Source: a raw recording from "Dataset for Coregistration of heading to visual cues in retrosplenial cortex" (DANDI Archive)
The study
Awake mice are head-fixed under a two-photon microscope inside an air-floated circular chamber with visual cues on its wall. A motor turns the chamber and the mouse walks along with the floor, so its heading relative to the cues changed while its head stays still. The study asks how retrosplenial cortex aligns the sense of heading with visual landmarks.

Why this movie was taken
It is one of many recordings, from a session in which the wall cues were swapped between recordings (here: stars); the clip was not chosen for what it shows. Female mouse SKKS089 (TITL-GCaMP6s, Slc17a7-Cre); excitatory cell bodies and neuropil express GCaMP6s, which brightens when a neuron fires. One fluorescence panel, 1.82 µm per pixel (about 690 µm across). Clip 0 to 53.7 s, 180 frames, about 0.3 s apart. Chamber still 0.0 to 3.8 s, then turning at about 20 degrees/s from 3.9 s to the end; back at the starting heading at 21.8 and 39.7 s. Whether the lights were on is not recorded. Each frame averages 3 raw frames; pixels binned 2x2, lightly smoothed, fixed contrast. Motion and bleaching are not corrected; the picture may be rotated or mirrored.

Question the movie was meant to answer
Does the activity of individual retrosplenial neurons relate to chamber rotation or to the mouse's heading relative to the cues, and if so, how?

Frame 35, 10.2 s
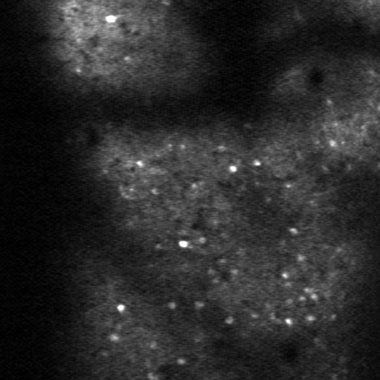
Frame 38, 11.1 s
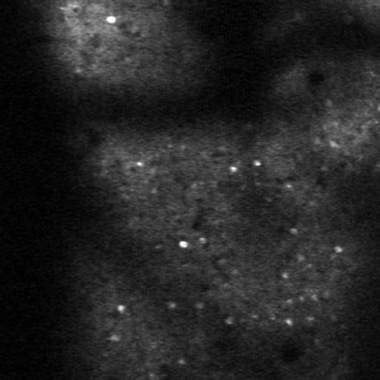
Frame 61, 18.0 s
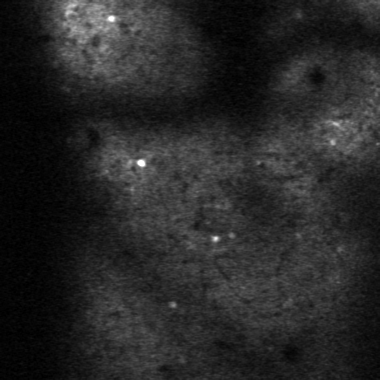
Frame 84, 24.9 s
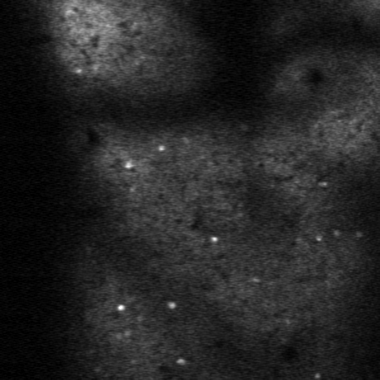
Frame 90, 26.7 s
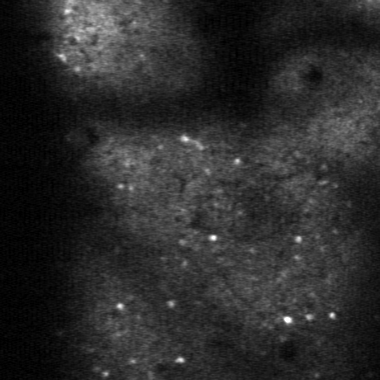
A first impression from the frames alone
The brain seems to run a repeating cycle: slow axial drift through a fixed order of cells, then an abrupt reset. Seen: after each jolt the right-hand patch is bright and finely textured with its bright soma or neighbours (about 10-12, 30.6, 38.1, 47.4 s). The opening neuron's site then lights (33.6 and 39.6-42.9 s; a close neighbour at 21-25 s). Next come the process, upper-patch somata, left pair and lower-edge neurons (26.7-29.1, 35.1-36.0, 44.4 s), and another jolt follows (29.4, 36.0-36.9, 45.0-46.2 s). The opening 0-7 s follows the later part of this order, and at 53.7 s the process is returning. Cycle lengths differ (about 20, 7 and 9 s), so the chamber period does not set them. Inference: the mouse may let its body twist or brace as the floor turns, then reset its posture in a bout that displaces the brain past its resting depth. The notes describe individual jolts but not this fixed sequence, which could mimic sequential firing.

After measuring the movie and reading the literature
Brain jolts in depth, then settles within seconds
As the chamber turned, this mouse's brain briefly left the imaged plane six times in 50 seconds and came back, so similar sets of cells appeared around most jolts; the proposed slow, steady drift through one fixed order of cells followed by a reset was not shown.

First, what could not be shown. There is no z-stack, paw or trunk record, so depth in micrometres and bodily cause are untested. The two tests the claim most needs, one order in every cycle and slow drift between jolts, came out against it or insensitive.

The jolts are real. In 6 of 6 excursions capillaries, which do not depend on firing, drop at least 3 SD in their lowest frame, almost to nothing in the two largest; two are marginal. Five of the six also move sideways by 3-10 µm. Two other lateral jumps, at 18.6 and 20.7 s, show no dip. During a jolt the microscope looks at other tissue, so cells that light up may only have come into view. Three-frame averaging and shear could blur part of the loss, but not vanish and restore the same capillaries over seconds.

A repeated sequence exists in a limited sense. With active-cell areas masked, the texture change between jolts is shared by 3 of 3 pairs among the last three intervals and 8 of 10 pairs among turning intervals. Adding the still opening weakens it to 8 of 15. The first interval is only weakly related to the others (0.11-0.19). A second recording of this mouse shows 10 of 15 pairs; the one testable recording with repeated jolts in another mouse shows 1 of 6, at the null threshold. Three others had too few jumps to test.

The shape is not shown to be a ramp and reset. Capillary contrast is flat between jolts, though it would miss shifts of a few micrometres. A run-up precedes 4 of 6 jolts clearly, not the 26 s one, and shares the jolt's direction (r=0.41). Contrast is back within about a second or two in 4 of 5 events, but not after the first. The post-jolt state is not opposite to the jolt (r=+0.22). Cell order agrees clearly in 1 of 6 interval pairs (0.69).

What fades after jolts has time constants of 1.2-2.3 s for texture and 1.4-1.8 s for cells, with 4.8 s after the first. Calcium decay under GCaMP6s would do this (established knowledge); the first event favours some mechanical settling. I infer a mixture. Heading is undecided: 3 of 6 events fall near the same heading.

Axial motion with false brightness changes is already published (PMC7318612). What is left is a recurrence in one mouse. Practically, frames within a second or two of jolts should be checked before testing tuning here; z-stack matching at the raw 10 Hz would separate drift from calcium decay.

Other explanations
R1. Slow axial drift through a fixed order, then reset (first reader). For: repeated masked texture in two recordings of this mouse; slow recovery after the first jolt. Against: vessel plateau in the followed intervals, order shared clearly in 1 of 6 interval pairs, post-jolt state not opposite to the jolt. Vessel contrast is flat-topped near focus, so shifts of a few µm are not excluded. About 15%.
R2. Purely neural: bouts evoke a repeated sequence at a constant plane. For: GCaMP6s-like decay. Against: vessel dips in 6 of 6 events and texture repeating away from active cells. Probably a component; alone about 6%.
R3. Locked to heading or turn. For: events near 8.7, 26.4 and 45.5 s lie at -1, -3 and 21 degrees, about one turn apart. Against: 29.4, 36.3 and 53.4 s lie at 57, -163 and 154 degrees. Three of 6 each way, so not settled; about 10%.
R4. Scanner, registration, averaging or display artefact. Each frame averages 3 raw frames, which can blur a fast jolt and spread it by about 0.3 s, producing part of a vessel loss and part of a one-frame run-up; it cannot make a 1.5 s run-up or return of the same capillaries. Only rigid shifts were corrected, so shear within a jolt frame can also lower contrast. The clip is an excerpt (540 of 7550 raw frames), so cycle counts are few. About 4%.

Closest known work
Nearest: PMC7318612 (Ryan et al. 2020; opened): axial shifts of several µm in head-fixed mice during running change ROI brightness and alter apparent correlations with speed, measured with dye-filled capillaries and a z-stack. Same: capillaries as depth marker, some ROIs brightening while others dim around movement. Differs: V1 synapses, treadmill, calibrated depth. Left as new: only that similar texture recurs between jolts in one mouse in a motor-turned chamber; no new mechanism.
PMC5327464 (hippocampal platform, 2017; opened): displacement tied to locomotion onset. Differs: hippocampus, no repeated sequence.
PMC9142688 (PatchWarp; abstract only): slow image distortion.
Searches on spurious sequences from focal drift and brain-abdomen coupling returned nothing closer.

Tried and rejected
Plain texture correlation across movies: dominated by fixed row noise in others. Dark-hole texture with cells included: a firing cell can fill a hole, so repeated with active cells masked. Cell-order correlation as proof: quiet-window control reached 0.66. Straight-line depth axis: post-jolt not simply opposite to the jolt, so no signed depth claimed. Hand-chosen intervals alone: repeated with software-chosen ones, where the still opening weakens the result. Vessel contrast: detects jolts but not shifts of a few µm; vessel masks were drawn from rest frames, which favours rest. A check failed on a library argument.

